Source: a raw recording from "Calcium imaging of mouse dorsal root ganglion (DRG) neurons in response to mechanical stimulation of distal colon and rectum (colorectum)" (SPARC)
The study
The authors removed mouse colorectum with its spinal nerves and DRGs still attached, kept them in warm Krebs solution, applied mechanical and then chemical stimuli to the colorectum, and imaged whole ganglia from T12 to S1 to find which neurons respond and where they lie.

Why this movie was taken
It is one of many routine recordings, not chosen for its content, and may be uneventful. T13 ganglion, female, 17.5 weeks, zymosan group (not explained in the record). The stimulus, read from the file name, is fluid flow along the colorectal lining (mucosal shear; 20-30 ml/min in the protocol); onset is not recorded. VGLUT2 neurons express GCaMP6f (brighter when calcium rises); only a small share serve the colon. Widefield. Top: fluorescence, reduced in size. Bottom: same field, aligned, each spot's rise over baseline relative to its surroundings (black none, white 4%), lightly smoothed; it hides field-wide changes, and focus shifts, movement, debris or dust can light it up. 175 frames, listed as 0 to 34.8 s, one kept in 12, so brief events can be missed. The record's frame rate and pixel size do not fit this file; scale unknown.

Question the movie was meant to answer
Do any neurons in this ganglion change calcium during mucosal shear, and if so, which and when?

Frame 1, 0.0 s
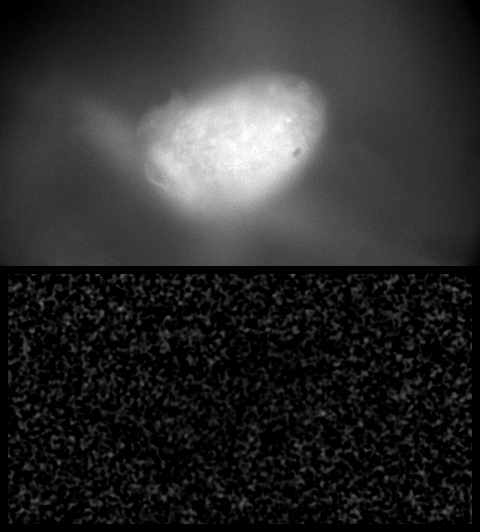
The T13 ganglion holds the cell bodies of sensory neurons, each sending one axon branch to the body and the other into the spinal cord. Here the capsule-bound ganglion glows as an oval mass, with fainter, out-of-focus strands leaving it that are probably its nerve or root. Most DRG neurons express VGLUT2, so GCaMP6f fills many somata packed in layers, and widefield light blends them into a haze in which few single cells stand out.

Fluid moving along the colorectal lining should deform nerve endings in the mucosa. If mechanically gated channels depolarize them enough, spikes travel to the ganglion and invade the soma, where voltage-gated calcium channels open and GCaMP6f brightens within a fraction of a second, then fades more slowly as calcium is cleared. Thoracolumbar colon afferents reach the gut mainly through the lumbar splanchnic nerves, and T13 probably contributes few, so perhaps only isolated somata, or none, will respond.

At this moment the ganglion appears quiet. The rise-over-baseline map shows only fine speckle, alike inside and outside the ganglion, with no soma-sized signal. The few brighter points in the raw image therefore reflect resting fluorescence, perhaps high GCaMP expression or autofluorescence, rather than demonstrated firing. Whether flow has begun is unknown.

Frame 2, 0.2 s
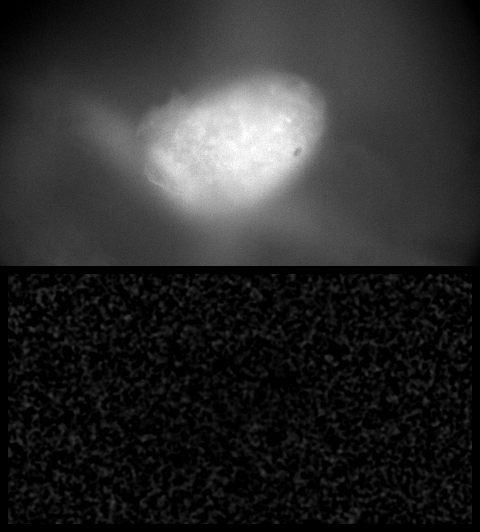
The ganglion stays quiet over this interval: no soma shows a calcium rise that stands apart from the background, and the resting GCaMP6f pattern of the packed cell bodies is unchanged. The map's speckle has faded everywhere, inside the ganglion and beyond it alike, so this is a drop in noise rather than neurons falling silent.

One faint, rounded spot now sits at or just outside the capsule edge, at the end of the ganglion away from the clearer nerve or root strand. It barely exceeds the speckle, and slight movement of that steep bright edge could produce it, so I would not call it a responding neuron unless it grows and persists like a somatic calcium transient.

The silence cannot yet be read as insensitivity to shear, because flow may not have started and most of these neurons probably serve targets other than colon.

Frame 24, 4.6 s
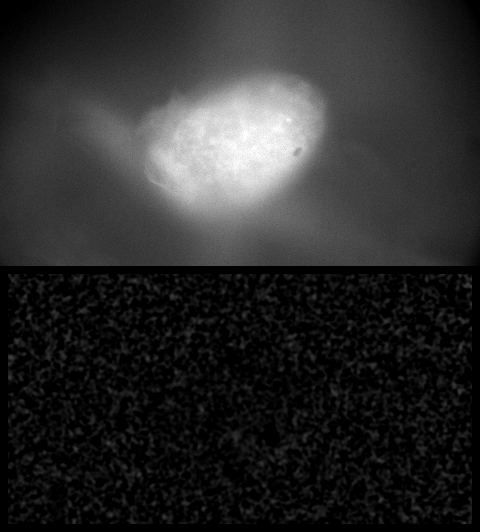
Two neighbouring neurons inside the ganglion, in the half nearer the clearer nerve or root strand, probably fired and then recovered, each with its own pattern. One rises first, at 0.4 s, and gives three calcium transients peaking near 0.6, 1.8 and 3.0 s, the later two reaching about 6% above its resting level. The other, a couple of soma widths away, rises abruptly at 1.0 s to about 4%, decays and is gone by 2.2 s. Fixed positions, fast rises and slower falls fit spikes opening voltage-gated calcium channels, followed by clearance; movement would more likely light up edges across the tissue. After its last peak, the first neuron loses about half of its calcium signal in roughly 0.6 s and is near baseline by 4.6 s.

The first neuron's transients are about 1.2 s apart, which suggests single spikes or short bursts at a nearly regular interval rather than one long discharge. GCaMP6f in DRG somata can resolve separate transients up to about 4 Hz [PMC6513768].

The onsets differ by about 0.6 s and only one cell repeats, so a common stimulus or coupling is possible but not indicated. Without a flow onset, spontaneous firing remains possible, so neither is yet a proven shear-sensitive colon afferent. The earlier spot at the capsule edge did not persist, supporting an artefact.

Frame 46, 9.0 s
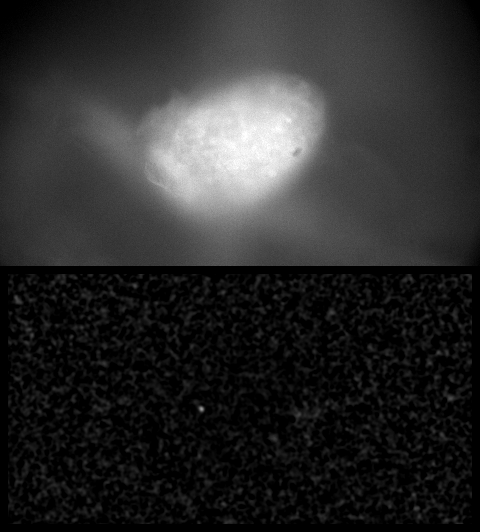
Two neurons become active in different ways. The one that fired repeatedly before, in the half of the ganglion nearer the clearer nerve or root strand, probably starts firing again: its calcium jumps by about 5% at 5.6 to 6.0 s, peaks again near 6.8 and more weakly near 8.0 s, nearly recovers by 8.8 s and is rising once more at 9.0 s. These are separate transients, a little over a second apart, so calcium largely clears between spikes or short bursts. The unchanged position shows that it is the same cell, and its earlier neighbour does not join in, which weakens the case for coupling or a shared drive to the pair.

Meanwhile a second neuron, in the opposite half near the dark speck, probably switches on and stays on. Its fluorescence is level until about 6 s, climbs steeply between 6.8 and 7.6 s, and holds about 5% above its starting level to 9.0 s. The change is compact and one-signed while other bright points stay within about 1%, so a focus shift or displacement is unlikely. A step without recovery fits fast, continuing spiking whose calcium transients fuse; slow clearance or calcium loading of a stressed cell could look the same. The rise-over-baseline map barely shows it here, because it lies below the baseline that the map uses.

Recurrent and sustained firing both fit either shear or spontaneous activity. The diffuse patch near the speck at 9.0 s is probably slight movement.

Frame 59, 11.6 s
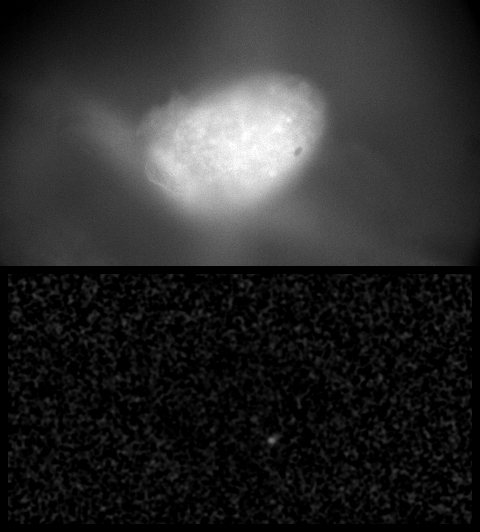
The recurrently active neuron, in the half of the ganglion nearer the clearer nerve or root strand, probably fires one more burst and then stops. Its calcium signal peaks at 9.2 s, nearly 6% above rest, has fallen to about 2% by 9.8 s and is near baseline by 10.4 s. This soma can therefore clear calcium within about a second, and the peak again follows the previous one by about 1.2 s.

The neuron near the dark speck, in the opposite half, does the reverse. Already bright, it gains further, from about 5% to 7% above its level at the start of the recording, and then holds that level to 11.6 s. Calcium entry is therefore probably still slightly ahead of clearance, as in a neuron that keeps spiking. The nearby speck shifts slightly, but other bright points do not change with this cell, so refocusing is an unlikely cause.

One cell falling silent while the other strengthens may be chance, because the second cell began rising well before the first stopped. Most neurons show no resolvable rise, and neither site can be tied to shear without a flow onset.

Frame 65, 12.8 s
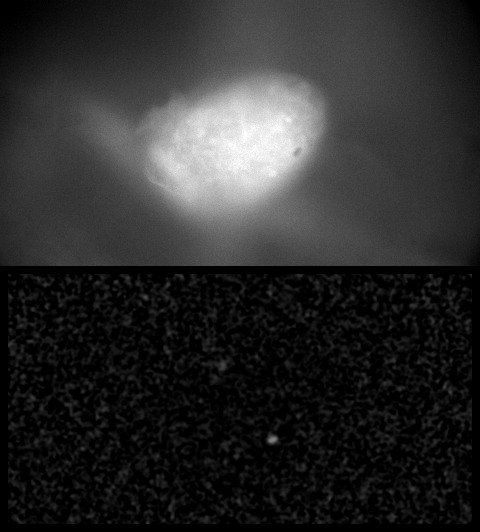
One neuron probably begins to spike near one long edge of the ganglion, roughly midway along it. Its faint, diffuse calcium rise emerges around 12.0 to 12.2 s, reaches about 2% at 12.4 to 12.6 s and is slightly lower at 12.8 s. The blur suggests a soma outside the focal plane. It lies several soma widths from the recurrently active neuron, so it is a different cell.

The neuron near the dark speck does not decay. Its signal strengthens slightly, from about 7% to nearly 8% above its starting level at 12.6 s, and it stands out as a bright point in the raw image because of this rise: at the start of the recording it was hardly brighter than its surroundings. Sustained spiking could keep that soma loaded with calcium. Sharpness across the ganglion is steady and other bright points are unchanged, so refocusing is a weak explanation.

The two time courses differ, which gives no sign of a common drive. Without a flow onset, neither can be credited to shear.

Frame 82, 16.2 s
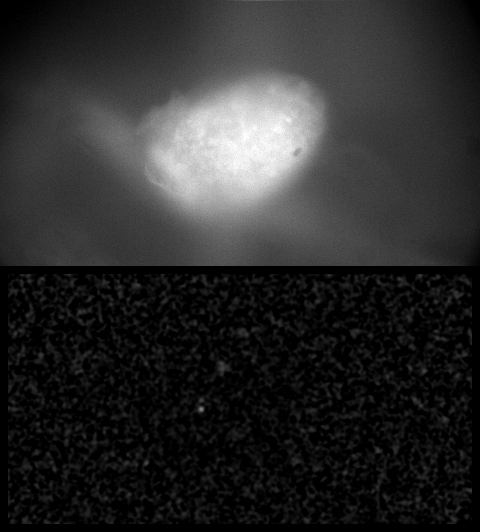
The recurrently active neuron, in the half nearer the clearer nerve or root strand, probably fires again, this time without sharp peaks. Its calcium climbs gradually from about 14.6 s, reaches about 3% by 15.6 s and stays near that level to 16.2 s. The position matches its earlier bursts closely. A slow, low rise fits weak or irregular spiking that adds calcium about as fast as it is cleared. A fainter point about one soma width away rises by 1 to 2% over the same seconds and is probably a neighbouring cell.

The neuron near the dark speck quietens but does not reset. Its fluorescence falls from nearly 8% to about 5% above its starting level by 15 to 16 s, so spiking probably slowed while pumps removed part of the calcium. The site's disappearance from the rise-over-baseline map at 15.0 s marks the map's baseline, not recovery.

The long-edge neuron stays slightly elevated, by about 1 to 2% with small fluctuations, through 16.2 s, consistent with weak repeated firing at one fixed place. Staggered activity in separate cells gives no sign of a shared shear response.

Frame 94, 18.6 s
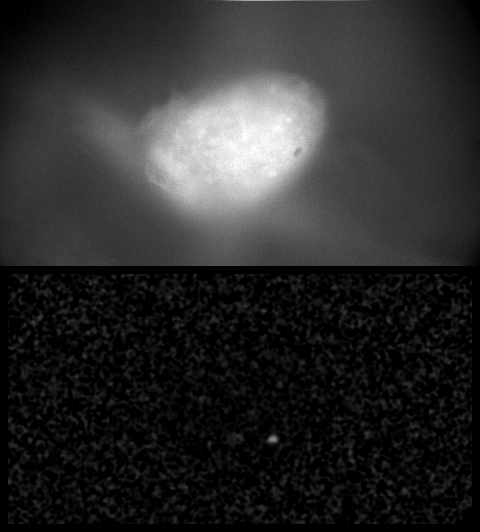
The neuron near the dark speck probably fires faster again. Its fluorescence, still about 5% above its starting level at 16 to 17 s, climbs to about 7.5% by 18.4 s and holds there at 18.6 s. A build-up over several frames fits a train of spikes adding calcium faster than the soma clears it. Other bright points nearby do not brighten with it, and the tissue shift is far smaller than a soma, which makes refocusing or displacement unlikely.

The recurrently active neuron in the half nearer the clearer nerve or root strand meanwhile recovers: its signal weakens from 16.4 s and is in the noise by about 18 s. The weak long-edge signal fades over the same interval.

Activity thus winds down at two sites as it intensifies at a third. Changes in rate within a continuing discharge fit ongoing intermittent firing as well as they fit shear.

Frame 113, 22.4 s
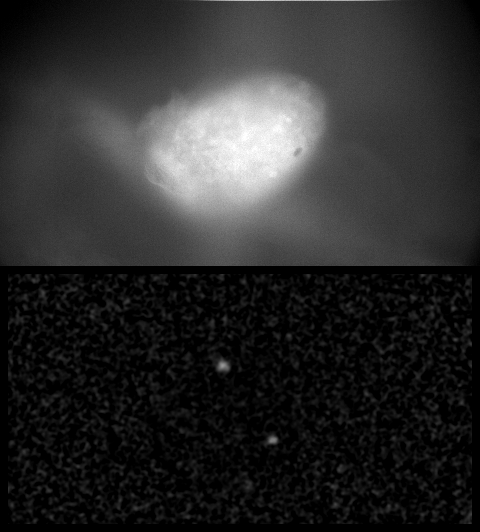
The long-edge neuron probably fires a stronger burst while the one near the dark speck is still active, so two well-separated somata are now elevated together. The long-edge rise is slight at 21 to 21.6 s, then climbs quickly through 22.0 s to about 4% at 22.4 s, as expected when spikes open voltage-gated calcium channels. It occupies the same place as the weak rises between 12 and 17 s, so it is probably the same, slightly out-of-focus cell. It lies several soma widths from the recurrently active neuron, which stays silent.

The neuron near the dark speck holds an almost flat plateau, about 7.5% above its starting level, throughout this interval. GCaMP6f should fade sooner after a single burst, so continued spiking is likely, although slow calcium clearance could contribute. Other bright points and the sharpness of the ganglion do not change in step with it, which makes focus a weak explanation.

The onsets are far apart, so overlap alone does not show a shared shear drive. Most of the ganglion shows no resolvable rise.

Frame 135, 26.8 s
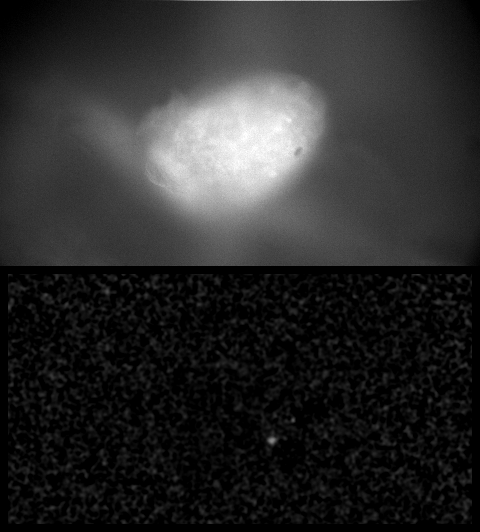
The long-edge neuron's burst ends: its calcium falls from about 4% at 22.4 s to half that by 22.8 s and is back near baseline by 23.4 s. Recovery in about a second fits a short burst followed by rapid calcium clearance, and shows that a cell here can reset quickly once spiking stops. A weak bump at the same place near 25.4 s is too close to the noise to call.

The neuron near the dark speck behaves differently. It stays about 7.5% above its starting level to 26.8 s, with no steady decline. Tonic spiking is probably replacing calcium as fast as pumps remove it; at high rates GCaMP6f transients in DRG somata fuse into a raised level [PMC6513768]. A cell that clears calcium unusually slowly is the main alternative. A tiny point flickers beside the speck around 24.6 and 26.8 s, where the speck's edge shifts slightly, but the soma's signal does not follow it, so displacement is not the cause of the plateau.

The cells' different durations give no sign of a shared shear drive.

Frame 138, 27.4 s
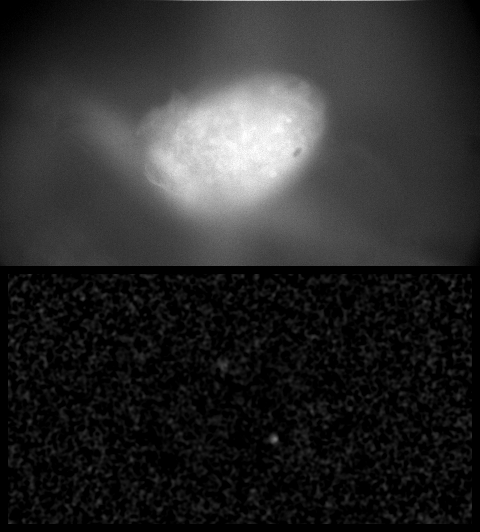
A weak calcium rise probably begins in the out-of-focus neuron beneath one long edge of the ganglion, roughly midway along it, while the neuron near the dark speck stays elevated. The new signal is absent at 26.8 s, reaches about 2% at 27.0 s and is slightly lower at 27.4 s. Its rapid onset fits a short run of spikes opening voltage-gated calcium channels. It lies within about one soma width of this site's earlier rises, so it is probably the same intermittently firing cell.

The neuron near the speck remains about 7% above its starting level, a little below its earlier plateau. The tissue shifts very slightly in this interval, but by far less than a soma, so the shift explains little of either signal. The tiny point beside the speck is gone by 27.2 s, fitting movement at the speck's edge. Nothing here ties either site to shear.

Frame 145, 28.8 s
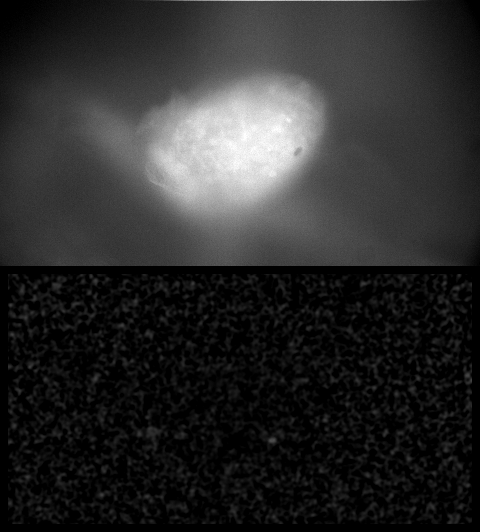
The out-of-focus neuron beneath the long edge probably stops firing and recovers. Its weak calcium signal is still about 1% at 27.6 s and gone by 28.0 s, so the whole rise lasted about a second, as expected if a few spikes let calcium in and pumps then cleared it.

Two other sites begin to lose fluorescence. The neuron near the dark speck declines without switching off, from about 7% to just over 6% above its starting level, so its spiking has probably slowed and clearance now outpaces entry. A broad, blurred patch the size of an out-of-focus soma, near the opposite long edge between that neuron and the earlier active pair, also dims relative to its surroundings, by a little under 1% by 28.8 s. It could be a deep neuron that had been firing steadily and is now stopping, a change that a map of rises cannot show. Because both declines start near 27 s, when the tissue shifts very slightly, a small change in focus could contribute, although comparable places elsewhere in the ganglion stay level.

A faint, diffuse patch at 28.8 s lies by the capsule folds, where slight movement is likelier than a firing soma. Nothing links these declines to shear.

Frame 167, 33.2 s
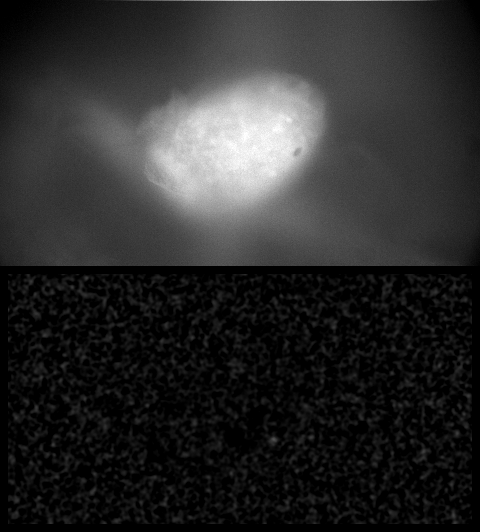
The ganglion is quieter for about 3 s, and then one neuron probably fires faster again. The neuron near the dark speck keeps losing calcium, falling from about 6% to about 4% above its starting level by 31 s, so its spiking has probably slowed, but it does not return to where it began. Its absence from the rise-over-baseline map between 29.6 and 32.4 s therefore does not mean that it is silent. It then rises again by about 2% at 32.6 to 33.2 s, as a few extra spikes could produce.

The blurred patch near the opposite long edge finishes dimming, about 1.3% below its earlier level by 31 s, and stays there. If it is a deep neuron, it has stopped firing or slowed for good in this interval. The recurrently active neuron and the long-edge neuron show no clear rise, and the diffuse patch by the capsule folds is gone by 29.6 s, supporting movement as its cause.

Partial decline and renewed rise fit a continuing discharge that varies in rate. However, flow may have stopped or changed unseen, so shear sensitivity remains unresolved.

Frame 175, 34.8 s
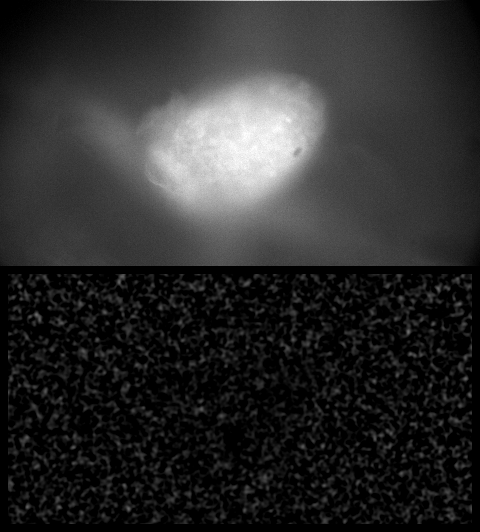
The recurrently active neuron, in the half of the ganglion nearer the clearer nerve or root strand, probably fires once more. Its calcium is at baseline at 34.0 s, jumps by nearly 3% at 34.2 s and is still about 2% up at 34.8 s, so the recording ends before it recovers. The fast onset fits spike-driven calcium entry, and the position matches its earlier bursts, which makes movement an unlikely cause. Noise rises across the whole rise-over-baseline map at 34.8 s and hides most of this signal there.

The neuron near the dark speck loses its brief extra rise by 33.4 s but ends the recording still about 5% brighter than it began, so its calcium probably never returned to the starting level.

Over the recording, a few neurons were probably active and out of step: one fired repeated short bursts, one fired once, one fired weakly near a long edge, and one switched to a long-lasting elevated state. Most neurons showed no resolvable rise. Without a flow onset, none can be identified as shear-sensitive, and spontaneous activity explains them equally well.

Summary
Colorectal afferents have their cell bodies in DRGs. Shear can open mechanically gated channels in their endings, sending spikes that invade the soma, where voltage-gated channels admit calcium and GCaMP6f brightens. In this T13 ganglion, four neurons were probably active while most showed no resolvable rise. One, in the half nearer the clearer nerve strand, gave separate transients of up to 6% at about 0.6, 1.8 and 3.0 s and again at about 5.8, 6.8, 8.0 and 9.2 s, a slower 3% rise at about 15-17 s, and a last burst from 34.2 s. A close neighbour rose once, by 4%, at 1.0 s and recovered by 2.2 s. An out-of-focus neuron near one long edge rose weakly from about 12 to 17 s, by 4% at 22.4 s and by 2% at 27.0 s. A neuron near the dark speck brightened by about 5% between 6.8 and 7.6 s and then stayed 4-8% above its starting level to the end. A blurred patch near the opposite long edge dimmed by about 1.3% from 27 to 31 s, possibly a deep neuron that stopped firing.

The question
The movie answers this partly. Some neurons probably changed calcium: the recurrent one, its neighbour, the long-edge one and the one near the speck, at the times above. The first three are the best supported, because another recording of the same ganglion at the same layer, probably during distension, shows calcium rises at the same three places. The long-edge site also rose by about 12% during a second shear recording focused on another layer. The speck site is real in the raw fluorescence and is not explained by focus or movement, but it was inactive in both of those recordings.

Whether shear caused any of this is not answered. Flow onset is unrecorded, the sites were not synchronized, and spontaneous firing fits equally well. Activity under both stimuli could mean afferents that sense both or ongoing discharge; mouse muscular/mucosal afferents, which do sense both, have been described in the pelvic but not the splanchnic pathway, and mucosal afferents are usually silent at rest [PMC6288476]. The listed times are uncertain: the frame rate is unverified. A map that hides field-wide changes cannot exclude weak, widespread responses.

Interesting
1. One neuron switched on within about a second and stayed elevated for over 27 s, while others recovered within one or two. This could reflect tonic versus phasic firing, very slow calcium clearance, or calcium loading in a stressed cell. I am fairly confident of the lasting rise, not of its cause. GCaMP6f transients in DRG somata fuse above about 4 Hz [PMC6513768], so patch recording at full frame rate would test it.

2. The recurrent neuron's transients came in runs about 1.0-1.2 s apart with a pause between runs. It could be ongoing rhythmic discharge, perhaps from inflammatory sensitization or nerve dissection, or bursts paced by pulsing flow or gut movement. I am confident of the recurrence but not of its cause. Compare no-flow baselines and timed flow pulses in zymosan and control ganglia, then block conduction in the peripheral nerve: in inflamed-paw mice, lidocaine on the nerve silenced spontaneous calcium activity in the L4 DRG [PMC11017743], whereas discharge arising in the ganglion should persist.

3. Two neighbours were active together near 1 s, but one led by about 0.6 s and the other did not join its later bursts. Coupling is therefore not favoured, although colonic inflammation does raise dye coupling between mouse DRG neurons, from 0.7% to 12.1% [PMC4602093]. Confidence is low, as chance would explain one overlap. Measure paired onsets over many trials, with and without a gap-junction blocker.

